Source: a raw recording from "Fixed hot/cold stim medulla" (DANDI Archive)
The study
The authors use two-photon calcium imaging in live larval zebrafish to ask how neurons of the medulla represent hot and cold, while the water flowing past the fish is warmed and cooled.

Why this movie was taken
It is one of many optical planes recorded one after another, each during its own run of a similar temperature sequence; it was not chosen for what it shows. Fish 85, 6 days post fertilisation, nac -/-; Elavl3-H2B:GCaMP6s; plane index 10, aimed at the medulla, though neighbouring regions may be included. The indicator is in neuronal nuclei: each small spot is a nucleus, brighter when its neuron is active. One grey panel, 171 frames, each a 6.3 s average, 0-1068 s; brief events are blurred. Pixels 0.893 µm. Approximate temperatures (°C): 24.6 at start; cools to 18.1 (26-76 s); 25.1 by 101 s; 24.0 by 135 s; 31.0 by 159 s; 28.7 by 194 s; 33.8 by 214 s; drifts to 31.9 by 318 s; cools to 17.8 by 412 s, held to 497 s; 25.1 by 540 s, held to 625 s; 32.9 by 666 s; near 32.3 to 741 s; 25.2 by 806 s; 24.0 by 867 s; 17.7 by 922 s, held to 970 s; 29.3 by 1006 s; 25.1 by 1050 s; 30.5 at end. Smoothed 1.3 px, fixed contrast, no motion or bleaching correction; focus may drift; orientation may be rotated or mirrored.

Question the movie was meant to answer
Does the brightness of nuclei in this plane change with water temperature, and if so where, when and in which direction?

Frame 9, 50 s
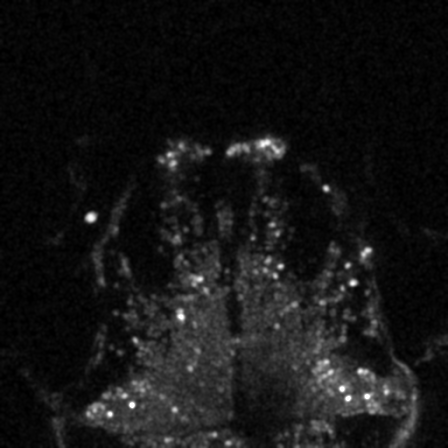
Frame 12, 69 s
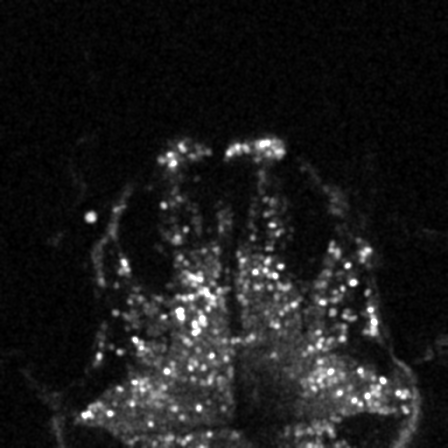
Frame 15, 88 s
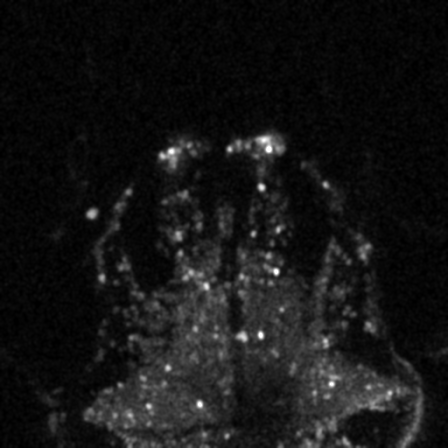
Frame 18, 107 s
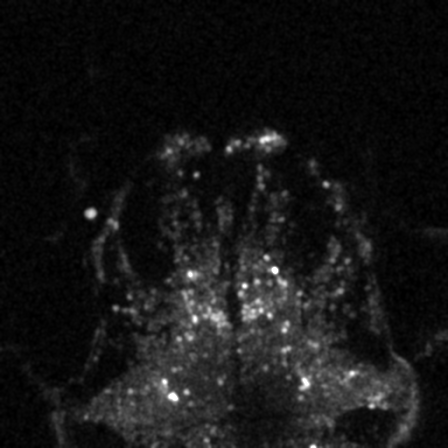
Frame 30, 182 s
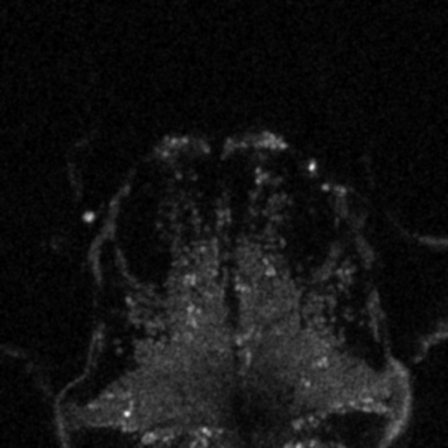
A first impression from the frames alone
A bilateral cooling-onset group has no fixed onset temperature. The frames show the same spots leading or joining early in all three strong coolings (50-57, about 358-371 and 873-880 s). They fade soon after the temperature levels off or reverses. By interpolation, onset is near 25-26 °C when cooling from heat at about 0.15 °C/s, but near 22-23 °C when cooling from 24 °C at about 0.11 °C/s. The group stays quiet during the fall from 32 to 25 °C at 741-806 s, also about 0.11 °C/s. Neither absolute cold nor size of fall alone explains this. Inference: the cells combine cooling rate with temperature, or filter it over tens of seconds. The opposite pair often fades first (69 s, 905 s), so the two sides may differ in adaptation.

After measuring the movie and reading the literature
Cooling-driven hindbrain cells fire at no fixed temperature
In one larval zebrafish, four measured hindbrain cells, two on each side, switched on in all three strong coolings but at a water temperature several degrees warmer when the cooling began from hot than from mild, and were silent in steady cold, so cold alone does not set their response.

Two limits come first. Swimming was not recorded, so behaviour cannot be excluded as the trigger; and the suggested difference between the two sides fails when single nuclei are measured.

The cells are real. A small cluster left of the midline and a pair on the right brighten at the same registered positions in three of three strong coolings. Four resolved nuclei reach half of their peak at 25.4 °C when the water falls from 32 °C, but at 20.2 °C in the first fall from 24.5 °C and at 22.2 °C (three of four) or 20.7 °C in the later fall from 24 °C. A faint rise precedes the first of these, from about 23.4 °C. All four are nearly silent during the slower fall from 32 to 24 °C (0.07-0.18 of peak) and the brief fall near 1024-1055 s (0.01-0.04), and they fall silent in steady cold.

Cold alone therefore does not drive them. Temperature alone explains 29% of the left trace, rate alone 69%, and combined rules about 89%. When each cooling is left out in turn, a cold threshold that follows recent temperature predicts the left group best (0.81, 0.89, 0.56), while a memoryless 'cold and falling' rule does worse (0.73, 0.37, -0.48). On the right the same rule gives 0.67, 0.48 and -0.22, a failure for the third cooling. Recent history is thus favoured, not proven; the fitted memory is some 6-8 s rather than tens of seconds, and rate and start temperature covary.

The sliding onset belongs to many cells: 44 of 53 cooling-transient nuclei in this plane, 37 of 60 in plane 13 of the same fish and 17 of 22 in one other fish start over 1 °C warmer from heat; planes 1 and 17 and fish 90 are weak or too few. Two of 53 and seven of 60 go the other way. The group was not matched by position elsewhere. It is early, with 25 of 247 nuclei ahead of it in the long cooling, but leads the median by only one frame in the first.

Averaging over 6.3 s blurs onset by up to about 0.9 °C, and background subtraction, smoothing and clipping alter amplitudes and durations; none can create a 3-5 °C shift in unclipped onset frames. Focus drift would not recur with three coolings on both sides (inference).

No source paper was found. The nearest paper opened shows combined rate and level coding with adaptation in fly cold nociceptors (PMC9358291). What remains is a central, vertebrate example in one plane of one fish: a known kind of coding, needing crossed ramps and tail tracking.

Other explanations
1. Fixed cold threshold (about 1%): contradicted by 25.4 °C against 20.2-22.2 °C in the resolved nuclei, by silence on the 17.8 °C plateau, and by held-out R2 of -0.13 to 0.42. A constant lag would push C2 onset lower, the opposite of what is seen (inference).
2. Pure rate or pure leaky derivative (about 8%): in-sample they predict C2 onset near 29 °C and a response at 1021-1055 s that is absent. Against my reading: rate alone beats the memoryless conjunction on held-out C2 and C3 (left 0.60 against 0.37, -0.25 against -0.48), though with a wrong C2 onset (30.1 °C).
3. Cooling-triggered swimming or arousal (about 13% as main cause): cannot be tested, no tail record. For it: all four nuclei jump in the same frame in C1 and in C2, when 40 and 23 of 350 ROIs also jump. Against it: only 10 of 350 in frame 140, no motion jump, responses of 30-60 s.
4. Motion, focus, bleaching, clipping (under 3% for onset): frame shifts at onset 0.10-0.36 px, median 0.32; clipping can distort peaks and durations only.
5. Lateral adaptation difference: about 15%; clipping and single-cell variety explain it better.

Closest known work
Nearest opened: PMC9358291 (passages). Drosophila larval CIII neurons code rate of fall, cold level and direction of change, with a cooling peak and adaptation. Same: rate and temperature combined, adaptation at steady temperature. Differs: peripheral insect nociceptors, fast ramps, maintained steady-cold firing, no distinct peak at -0.1 °C/s. Left as new: central vertebrate cells silent in steady cold, whose onset moves by about 3-5 °C with starting condition at 0.1-0.15 °C/s.
PMC12151342 (passages): zebrafish thermal behaviour and modelling; passages show no such cell group.
PMC4843090 (opened, one passage): insect cooling/warming channels.
PMC4558426 (abstract only): two ant cold-sensitive neurons code different thermal parameters.
From memory, not opened: mouse spinal imaging of adapting responses to relative cooling; zebrafish heat-evoked swimming circuits. If these hold as recalled, little beyond the location is new.

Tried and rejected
Fixed threshold, rate-only and leaky-only rules as full explanations. Motion or focus. A property special to this group. Side-specific adaptation. My earlier view that a memoryless rule serves as well as one with memory: true in-sample, not on held-out coolings. Not possible here: tail tracking, crossed ramps, exact temperatures, registration of planes in depth.

